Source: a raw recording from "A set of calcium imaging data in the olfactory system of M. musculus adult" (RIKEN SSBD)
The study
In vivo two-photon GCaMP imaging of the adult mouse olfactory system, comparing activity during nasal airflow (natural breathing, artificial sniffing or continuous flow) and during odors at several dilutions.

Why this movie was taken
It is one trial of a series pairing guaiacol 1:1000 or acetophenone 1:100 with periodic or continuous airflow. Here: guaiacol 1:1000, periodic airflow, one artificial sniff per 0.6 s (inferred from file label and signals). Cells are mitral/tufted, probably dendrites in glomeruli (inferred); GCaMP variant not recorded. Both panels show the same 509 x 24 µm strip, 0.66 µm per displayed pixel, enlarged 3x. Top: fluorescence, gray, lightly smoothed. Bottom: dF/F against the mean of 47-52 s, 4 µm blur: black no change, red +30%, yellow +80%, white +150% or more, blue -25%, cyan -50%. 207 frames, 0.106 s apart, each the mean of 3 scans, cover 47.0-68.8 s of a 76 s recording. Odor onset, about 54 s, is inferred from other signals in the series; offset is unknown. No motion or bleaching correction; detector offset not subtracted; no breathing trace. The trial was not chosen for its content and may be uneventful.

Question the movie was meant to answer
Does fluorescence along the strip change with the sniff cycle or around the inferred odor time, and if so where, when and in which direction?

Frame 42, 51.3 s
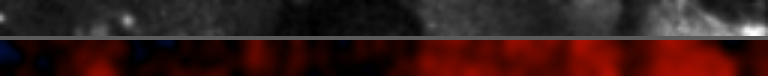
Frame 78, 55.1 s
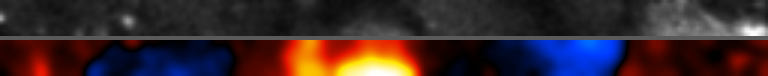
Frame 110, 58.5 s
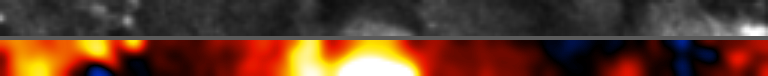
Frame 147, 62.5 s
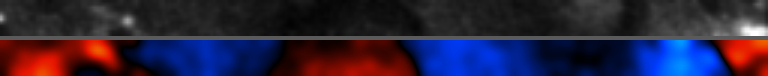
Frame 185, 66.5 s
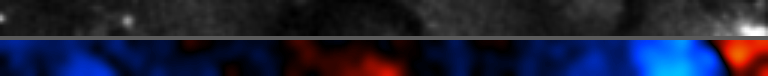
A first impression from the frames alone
A glomerular tuft silent to airflow gives ten near-equal odor pulses on a raised floor, then drops sharply. Seen: the tuft is flat through about 12 airflow cycles. It then jumps past 150% in about one frame near 54.6 s and gives about ten pulses of similar saturated height and spacing (kymograph). It loses most of its floor near 60.6-61 s. Established: receptor adaptation and presynaptic inhibition often shrink responses over repeated sniffs. Inference: this tuft separates odor drive from airflow drive almost completely and shows little adaptation, while other tufts in the strip decline. The map saturates at 150%, so modest decline of the peaks could be hidden in the display.

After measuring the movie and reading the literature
Steady odor pulses in a weakly airflow-driven tuft
One patch of smell-relay dendrites barely follows clean air but gives ten nearly equal responses to ten pulses of guaiacol in 3 of 3 trials; the same patch fades quickly to a second odor in 3 of 3 trials, so the steadiness is not a fixed property of the patch.

A dim tuft in the strip gives ten nearly equal pulses to guaiacol in 3 of 3 trials. What causes this steadiness could not be tested: there is no odor trace, no breathing trace, no input imaging and no dilution series. Indicator saturation remains possible, at about one in four.

The first reader worried that the saturated color map hid a decline. It hides little. In the unclipped gray panel the late peaks are 0.95-0.96 of the early ones. The movie's three-scan averaging would itself give scatter of 3.6% in a perfectly steady train, and would still show a 15% decline as 0.90. The true decline is probably 5-8%.

Four parts of the description need narrowing. Onset takes two to three frames. The raised floor is mostly unfinished decay, since troughs match the final pulse at the same delay in two trials, with some excess in the third. The late drop is that decay without another pulse, followed by a slow tail. The tuft is not quite silent to airflow: a small 1.66 Hz rhythm appears in 4 of 4 periodic trials and 0 of 2 continuous ones. It is 12-19 times smaller than in the bright neighbour, but 7-9% of the dim tuft's own baseline against 25-29%, and may be bleed. Nor is the tuft alone, because the left-end tuft is equally steady.

The other movies say what the steadiness is not. With continuous airflow, guaiacol still gives ten near-equal pulses in the one trial available, so a sniff rhythm already running is not needed. The odor was probably delivered in pulses (inference). Under acetophenone the same tuft's peaks fall to 0.45-0.67 in 3 of 3 trials, while another tuft stays at 0.90-0.97. Part of the late acetophenone signal may be bleed, which would make the tuft's own decline larger. Steadiness thus depends on the odor in this tuft; a stronger drive by guaiacol is a plausible but untested reason.

This is ordinary in the work I could open. PMC8059884 describes persistent and adapting trains across inhalations that vary with odor and concentration. PMC13116878 notes that airflow drives only some glomeruli. The likely source paper, Iwata and colleagues 2017, could not be opened. What is left is one particular case, in one field.

One leftover is noted. After guaiacol the tuft's airflow rhythm grows three- to six-fold in 2 of 2 periodic trials, centred on the tuft. It does not grow after acetophenone. Odor left in the nose and carried by each sniff is the simplest account; purging the nose would test it.

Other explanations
1. GCaMP or calcium saturation hides a decline over 15%. For: several tufts plateau at 65-85 gray units; pulses narrow slightly. Against: mid-range cycle means hold at 0.94-0.99 and troughs are near-steady; other tissue reaches about 120 units. A larger guaiacol response that saturates while a smaller acetophenone response does not could itself create part of the odor contrast. Not excluded. Probability 0.25.

2. Display saturation, frame averaging or excerpting. For: the map is white above 150%. Against: the gray panel is unclipped; simulated averaging keeps 91-93% of the peak and gives 3.6% scatter with no decline, so it accounts for the small scatter but cannot hide a 15-30% decline. The excerpt contains the whole train. Probability below 0.03.

3. Acetophenone signal here is only bleed. For: C plus mid fits 51-70% of its variance; the late map no longer resembles the guaiacol map (r 0.17-0.22), so late values may be partly bleed. Against: the early map does resemble it (r 0.87-0.89) and dips toward both edges. Late bleed would make the tuft's own decline larger. Probability 0.1.

4. A special non-adapting glomerulus. Against: 3 of 3 acetophenone trials. Probability 0.05.

5. Pre-odor rhythm is bleed from C. For: phases within about 4-33 degrees; frame-wise correlation with C 0.50-0.72, slope 0.04-0.075. Against: nothing decisive. Probability 0.5.

6. Motion or focus. Against: same shape in 3 of 3 trials, neighbours differ in time course. Probability below 0.03. No frame registration was run.

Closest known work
Nearest, PMC8059884 (opened at passages): glutamate and calcium at mitral/tufted tufts over successive inhalations. Same: the commonest pattern is inhalation-linked transients that persist and return quickly to baseline; other glomerulus-odor pairs adapt; pattern varies with odor and concentration. Differs: other odors, 2 Hz inhalation, 2 s odor, no comparison of periodic with continuous airflow. Left as new: only this particular case, with the same train under both airflow modes.

PMC13116878 (opened): summarises that airflow drives only some glomeruli. No odor-pulse trains.

PMC6597857 (opened at passages): clean-air responses in 9.5% of superficial tufted cells and no mitral cells; post-odor transients attributed to incomplete clearance. Cell bodies, slow inhalation.

PMC8474650 (opened at passages): output declines over repeated 3 s presentations while input is stable. Longer repeats, 6 s gaps.

PMC4672005 (opened): abstract reports temporal profiles changing with concentration and adaptation; passages read added nothing.

PMC4585128 (search abstract only): habituation after 30 s of odor.

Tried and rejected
Display saturation, duplicated frames and gray clipping. Averaging as a way to hide a large decline (simulation). A tonic floor separate from decay: not needed in the main movie or 62, but movie 63 leaves an excess, 37.3 v 31.5. Positive control for adaptation: the same measure finds the acetophenone decline in this tuft. Controls for the airflow fit: finds C in periodic flow, nothing before odor in continuous flow. The region summaries of a check swapped phase and error and were redone in a check. A cycle-mean ratio for tufts with little net change (C, D, E, mid under guaiacol) is meaningless and was not used.

